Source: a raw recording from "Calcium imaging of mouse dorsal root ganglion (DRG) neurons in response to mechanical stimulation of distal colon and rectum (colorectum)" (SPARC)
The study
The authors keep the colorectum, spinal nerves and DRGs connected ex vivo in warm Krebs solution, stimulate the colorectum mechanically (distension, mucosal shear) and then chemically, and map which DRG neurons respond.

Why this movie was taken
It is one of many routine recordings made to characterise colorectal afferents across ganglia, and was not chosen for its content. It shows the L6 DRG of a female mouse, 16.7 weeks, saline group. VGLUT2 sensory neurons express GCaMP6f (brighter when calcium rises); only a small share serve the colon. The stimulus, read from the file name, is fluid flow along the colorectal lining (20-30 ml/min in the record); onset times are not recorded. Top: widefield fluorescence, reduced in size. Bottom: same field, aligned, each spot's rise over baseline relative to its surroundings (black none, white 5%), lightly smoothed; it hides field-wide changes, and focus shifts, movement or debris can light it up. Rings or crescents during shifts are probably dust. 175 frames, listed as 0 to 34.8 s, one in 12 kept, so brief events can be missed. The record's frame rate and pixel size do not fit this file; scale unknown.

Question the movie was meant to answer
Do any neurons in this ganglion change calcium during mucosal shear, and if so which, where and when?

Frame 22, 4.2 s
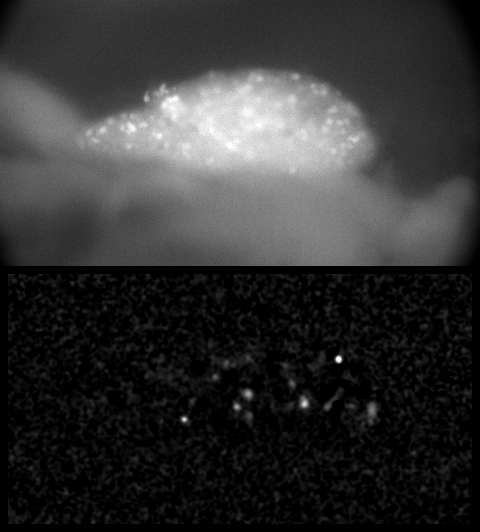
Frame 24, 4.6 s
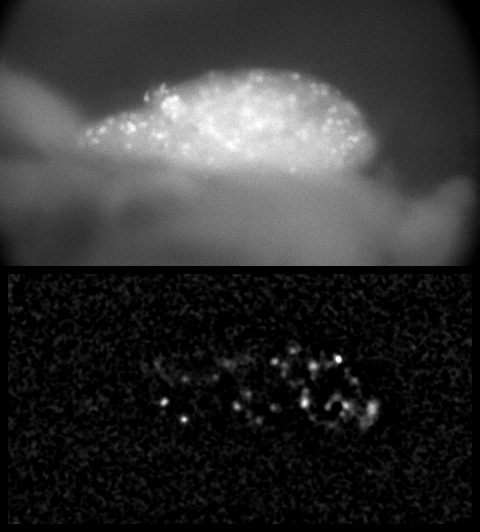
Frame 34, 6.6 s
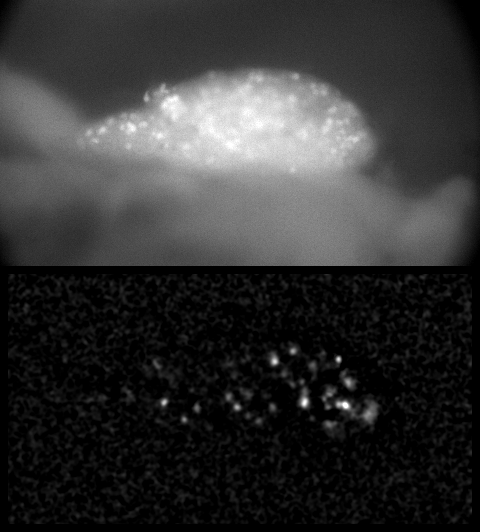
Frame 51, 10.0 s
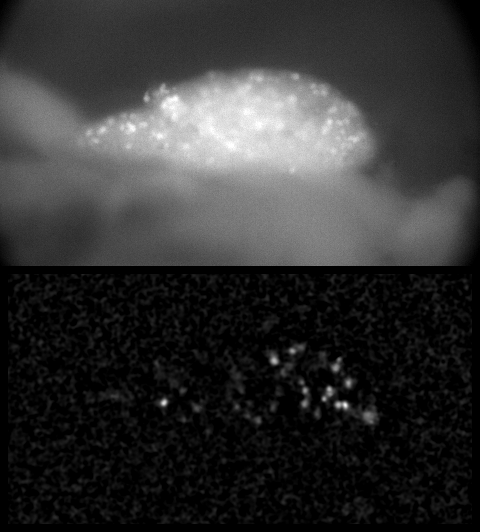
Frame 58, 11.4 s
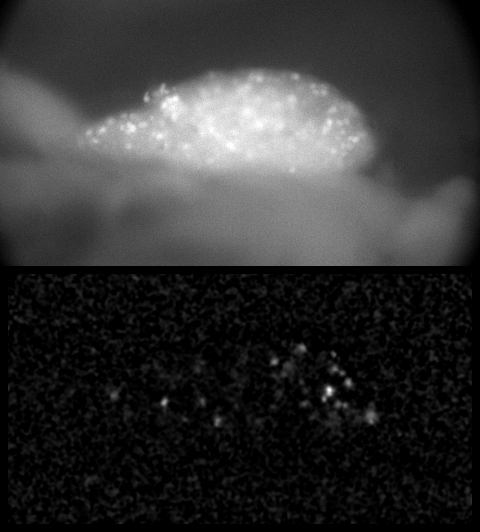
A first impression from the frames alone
Two neurons start firing from quiet at the inferred flow onset and keep pulsing as the tissue relaxes. Seen: the outer soma is quiet to 4.2 s, reaches about 8% by 4.8 s, re-rises at 6.0, 8.4 and 9.4 s, and gives an isolated transient near 14.6 s while the ganglion is still. Its neighbour is silent until 4.8 s and then pulses. Established: quick rises decaying over 1-2 s fit single spikes or short bursts in this preparation. Inference: the first rise could include focus change, but the later separate pulses during smooth relaxation fit spiking better. A phasic onset followed by irregular firing would suit a shear-sensitive colonic afferent. Traction on the nerve or ganglion could also start such firing, and no onset time was logged.

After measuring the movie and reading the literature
A gut-sensing neuron answers flow and bowel inflation
One nerve cell in a mouse ganglion lit up when fluid apparently began to flow along the attached bowel and again at 7 of 8 apparent inflation steps, which fits a known type of gut sensory neuron, while its neighbour did so less consistently.

The question is whether two cells in the lower blunt half of this L6 ganglion begin firing when fluid starts to move along the colorectum. No stimulus-free, nerve-cut or pressure-logged recording exists here, so the cause remains inferred.

The outer cell behaves as described. It is flat for four seconds, brightens as the ganglion jerks at about 4.2-4.4 s, and gives 5 of 5 stated upstrokes, at 4.6, 6.0, 8.4, 9.4 and 14.6 s. The jerk also brightens the surroundings by about 4-6%, so the first rise alone would be weak evidence. The last pulse is stronger: a soma-sized spot, larger than at any of 3,122 comparison positions, decaying in about 1 s while the tissue is still. It is a calcium transient; spikes are inferred from published validation.

The inner cell is less tidy. It pulsed at 2.4 s, so was not silent, its onset step is borderline (5.1% of positions match it), and it pulses to 33 s. A third cell nearby fits 'silent, then pulsing' better, but starts in two other files at times unrelated to the stimulus.

Other recordings of the ganglion set the interpretation. The outer cell rises above the spatial null at 7 of 8 apparent distension steps and falls at 8 of 8 releases. At flow onset it changes by 6.0, 3.0 and -1.1% in three shear files. It also shows earlier events in two of these files, so it is not always quiet before a stimulus. The inner cell responds to distension in 1 of 2 files, and clearly at shear onset in one file, where the outer cell is silent. All three L6 shear files jerk at 4.2-4.6 s, which supports reading the jerk as flow onset.

Response to flow and to all four distension steps is the published definition of a muscular-mucosal afferent, reported as 18.4% of L6 colorectal afferents. For the outer cell I favour this class at 55%; a stretch afferent excited by flow pressure is the main rival. For the inner cell the class is open. 'Shear-sensitive' is only partly supported. Ganglion traction is less likely, because a small displacement gave the largest distension response, although later steps began from a raised baseline.

The source paper and its predecessor describe this class, low-frequency firing under flow, and the transient size and width. These cells are not named in the passages read. The observation is real for one cell, partial for its neighbour, and ordinary. Repeated flow trials at one focal plane with a pressure log would separate shear from stretch.

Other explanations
1. Pressure or stretch produced by flow, not shear: the outer cell would be a stretch (low-threshold muscular) afferent. For: it follows distension better than shear (7 of 8 steps against 2 of 3 shear onsets, one weak), and its largest shear response is in the file with the largest jerk (0.30 px; 0.12 and 0.18 px gave weak and none, not in order). Against: nothing decisive; no pressure log. About 25%.
2. Traction on nerve or ganglion. For: onset coincides with the jerk. Against: in lyr2_2 the 0.17 px step gave the outer cell about 10% and the two 1.3 px steps gave 5.4 and 0.4%, although from a raised baseline; the 14.6 s pulse came without a jerk. About 10%.
3. Focus or motion artefact. It adds to the first rise and to distension steps: the steady soma (354,140) showed distension-locked changes in lyr3_2 (p<0.01). Rejected as a full account by the spatial null, compact spot, still tissue and low registration sensitivity. Under 5% for the outer cell; about 15% for the inner.
4. Spontaneous firing. Unlikely alone for the outer cell, though it has pre-onset events in two files. Plausible in part for the inner (active at 2.4 s and to 33 s). Quite plausible for (329,125): it starts at about 12-14 s in lyr1_4 and lyr2_2, although it rises at 3 of 4 distension steps in lyr3_2.

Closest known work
PMC6513768 (Guo 2019; opened in part) is the nearest. Same: L6 DRG, VGLUT2/GCaMP6f, flow of 20-30 mL/min and 5 s distension steps; 18.4% of L6 colorectal afferents are muscular-mucosal; single spikes give more than 3% and recover in 1-2 s; the Fig. 3C caption is a typical shear-flow response. Differs: population classes; the passages read do not discuss one cell failing in a repeat shear trial.
PMC7991386 (Bian 2021; opened in part). Same method and classes, with motion correction. Differs: male animals; these cells not described.
PMC3791392 (seen only in search, a check, not opened): stretch-activated firing of colon afferent endings, imaged in the wall rather than in the ganglion.
Left as new: only the trial-to-trial variability of the shear response, in one cell of one ganglion.

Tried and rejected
Registration failed once on a keyword and was redone. Regression on displacement, sharpness and annulus explains 77% of the outer trace's variance (the shared slow time course limits what this shows) but leaves 2.7-2.9% at 14.6 s. An automatic onset count put 12 of 29 first events in the 4-5 s bin; it mixes optics with calcium and is not used. A flow-off step near 26 s, seen in lyr3_3 (26.4 s), did not pass threshold in the main movie. The S1 ganglion jerked at about 8.6 and 30.6 s, suggesting a 22 s flow window, but cannot test these cells.
Excerpting and projection: traces come from the raw top panel, not the processed lower one; the five outer transients stay above half-rise for 3 to 7 kept frames, so keeping 1 frame in 12 did not create them, though faster spikes could be missed. Widefield blur from deeper cells cannot be excluded.
The first draft said that both cells respond at every distension step. The spatial null did not support that, and the claim was narrowed.

